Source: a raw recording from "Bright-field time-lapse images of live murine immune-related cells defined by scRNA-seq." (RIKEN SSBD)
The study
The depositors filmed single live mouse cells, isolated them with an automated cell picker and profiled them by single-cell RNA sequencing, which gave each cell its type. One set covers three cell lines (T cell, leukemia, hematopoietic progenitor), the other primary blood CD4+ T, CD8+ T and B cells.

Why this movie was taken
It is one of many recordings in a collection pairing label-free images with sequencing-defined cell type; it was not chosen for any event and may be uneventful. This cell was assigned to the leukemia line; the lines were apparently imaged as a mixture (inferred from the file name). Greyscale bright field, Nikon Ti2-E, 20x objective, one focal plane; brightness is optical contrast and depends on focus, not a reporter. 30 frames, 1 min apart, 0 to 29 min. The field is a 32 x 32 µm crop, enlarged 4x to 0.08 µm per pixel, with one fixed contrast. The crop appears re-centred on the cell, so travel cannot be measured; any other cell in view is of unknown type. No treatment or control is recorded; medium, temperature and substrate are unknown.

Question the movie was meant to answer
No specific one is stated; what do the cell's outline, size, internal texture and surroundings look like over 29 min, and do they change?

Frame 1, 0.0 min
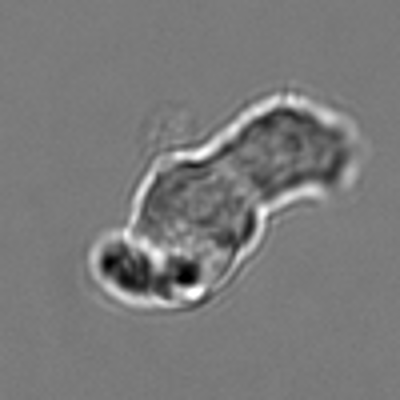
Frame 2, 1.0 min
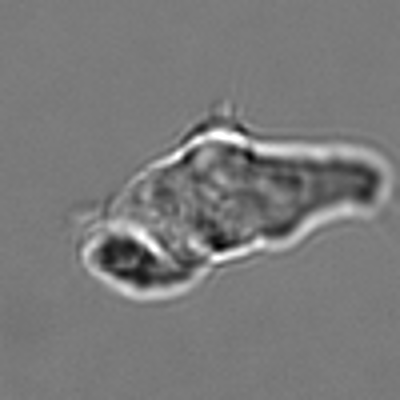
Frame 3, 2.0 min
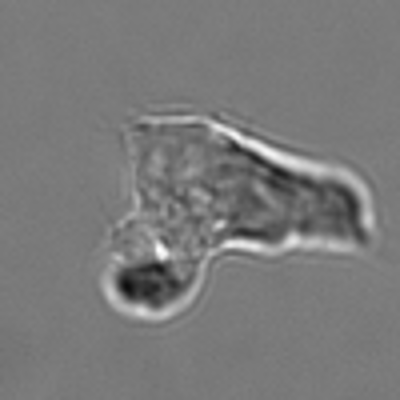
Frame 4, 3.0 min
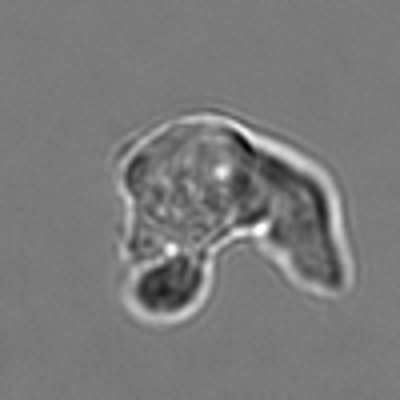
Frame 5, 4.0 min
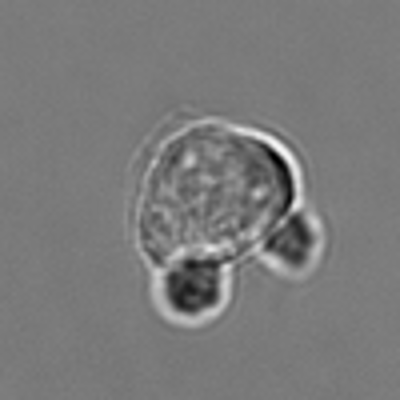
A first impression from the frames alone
Two rear-like ends swing toward each other while protrusion stays on the opposite flank. Measured by eye from the body centre, the angle between lobe tip and bulge closes from nearly opposite (roughly 165 degrees at 0 min) to about 140, 90 and then about 70 degrees at 1, 2 and 3-4 min. The fringe (0 min), spike (1 min) and thin margin (2 min) all lie on the widening side. My notes followed each appendage separately and missed this joint movement. Leukocyte rears are usually thick and contractile and fronts thin and ruffling (established). I infer that the cell may have begun with two competing rears, or a rear and a stalled old front, and that a new lateral front swept them together before both were absorbed. Pivoting around an attachment or bending of a flexible cell could give the same geometry.

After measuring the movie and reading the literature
A crawling cell hauls in its tail, rounds up
In one crawling mouse leukemia cell two thick ends came together over four minutes, and tracking against the fixed background suggests, without proving, that one was its front and the other its tail, drawn in before the cell rounded up.

What cannot be tested comes first: there is no marker for front or rear, one cell shows this event (0 of 5 other movies does), and the first minute of travel rests on one registration.

The two thick ends do come together. From the body centre, the angle between long lobe and round bulge falls from 165 to 65 degrees between 0 and 4 min. Automatic outline peaks agree overall but show no closure in the first minute. The gap between the ends, which needs no body centre, halves by both methods, so crop re-centring cannot explain it.

Which end leads was hidden by the re-centred crop. A faint fixed background pattern recovers crop travel: correct peaks stand above flipped frames and other movies, and sums from 1 min on close within one native pixel. Sums that start at 0 min do not lock, so that step is weaker.

In the recovered frame the lobe tip advances about 6 µm in the first minute while area is lost around the bulge. Allowing the largest later jitter leaves 4.6-7.8 µm. From 1 to 4 min the bulge is drawn 9.5-11.6 µm rightward, towards the lobe side. The lobe tip is then displaced down and retracts, though hand and automatic tips disagree on whether it was still at 1-2 min. In two other leukemia cells, fast steps point away from the persistent dark appendage in 12 of 14 and 10 of 10 cases; slow steps do so less reliably. In one of them a second dark end leads in 4 of 4 frames, so darkness is no proof of a rear. I therefore infer lobe = front and bulge = uropod-like rear, at 65-70%.

The opposite flank did protrude, gaining 17 and 19 µm² in the first two intervals. From 2 min it gained nothing and lost 16, 20 and 11 µm². The thin margin at 3-4 min is a withdrawing edge. Two rears swept together by a lasting opposite front is thus poorly supported. The first reader's other option, a rear plus a stalled old front, fits, and a brief side protrusion may have helped bend the cell; its causal role is untested. Tilt out of the focal plane, a pivot or a bleb-like bulge remain possible.

The record says nothing on motility, and no source paper was found. Withdrawal of a losing front is known, most closely in HL60 cells. What remains new is one unlabelled example. The practical lessons are that travel can be recovered from these crops and that a thin edge in a still need not be advancing.

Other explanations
1. Two rears swept together by an opposite front: about 8%. For: both ends have thick dark rims; the flank gained area for two intervals, and the angle closed most from 1 to 3 min, overlapping the second gain. Against: lobe tip advances at 0-1 min; flank gains 0 and retracts from 2 min while closure continues; dark ends lead in 4 of 4 plate6_26 frames.

2. Rear plus old front, with a short-lived failed lateral front (the first reader's second option): about 50%, a subset of the best explanation. For: two intervals of lateral gain. Not shown: that this front caused the closure.

3. Pivot about an adhered lobe tip: about 10-15%, may coexist. For: hand tip fixed at 1-2 min. Against: the automatic tip moves 2.7 um then, and both move more than 4 um next. Adhesion is not visible.

4. Bulge is a bleb or attached fragment: about 15%. For: round, dark, later granular. Against: continuity with the body and trailing position.

5. Drift, flow or stage shift: about 3% for the closure, since one translation cannot bring two ends together. It could inflate the 0-1 min travel; movement of the lobe outward then depends on it being under about 3 um.

6. Out-of-plane swing: part of the lobe may pass under the body at 4 min, so apparent shortening may not all be retraction; about 10% as a contributor.

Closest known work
Nearest, PMC10150694 (opened, passages): in HL60 cells with competing fronts, the losing front commits to retraction and myosin accumulates there after the decision. Same: one active end stalls and is withdrawn. Differs: obstacle-split fronts in channels, labelled, no rounding. Left as new: only this unlabelled single example, in open medium, of both ends folding to one side before rounding.

PMC7265309 (opened, passages): dendritic cells retract all but one protrusion through microtubules, Lfc, RhoA and myosin. Differs: complex geometry, chemokine.

PMC2808253 (opened, passages): nocodazole-treated T cells turn often; transient uropod-like protrusions retract. Differs: drug.

PMC7010256 (opened, passages): 10-38% of CLL cells polarise spontaneously, with CD50-rich uropods; polarised cells move faster. Differs: human primary cells, no collapse sequence in the passages read.

PMC2928276 (opened, passages): TCR activation removes the uropod and stops T cells.

PMC3808352 (abstract only): filamin-A and RhoA in neutrophil uropod retraction.

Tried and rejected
Rim-halo brightness as a front/rear map: noisy, low at the lobe tip at 0 min, and a thin rim marked a withdrawing edge at 3-4 min. Protrusion on the outer bisector: it lies at 107-120 deg and does not match the thinnest sector. Direct registration of frame 1 to frames 3-6: at null level, so frame 1 is placed only through frame 2. Same-numbered-plate movie as a drift control: shifts differ, but several intervals fail to register and simultaneous filming is unknown. Stationary lobe tip at 1-2 min: withdrawn as a firm claim, since automatic peaks disagree.

Could processing make the result? Re-centring moves both ends together and cannot change the gap. Bicubic 4x enlargement and fixed contrast add no rotation. No frames were averaged. One focal plane and 1-min sampling do limit it: the lobe may tilt or pass under the body, and growth of a new lobe corner cannot be told from a swing.

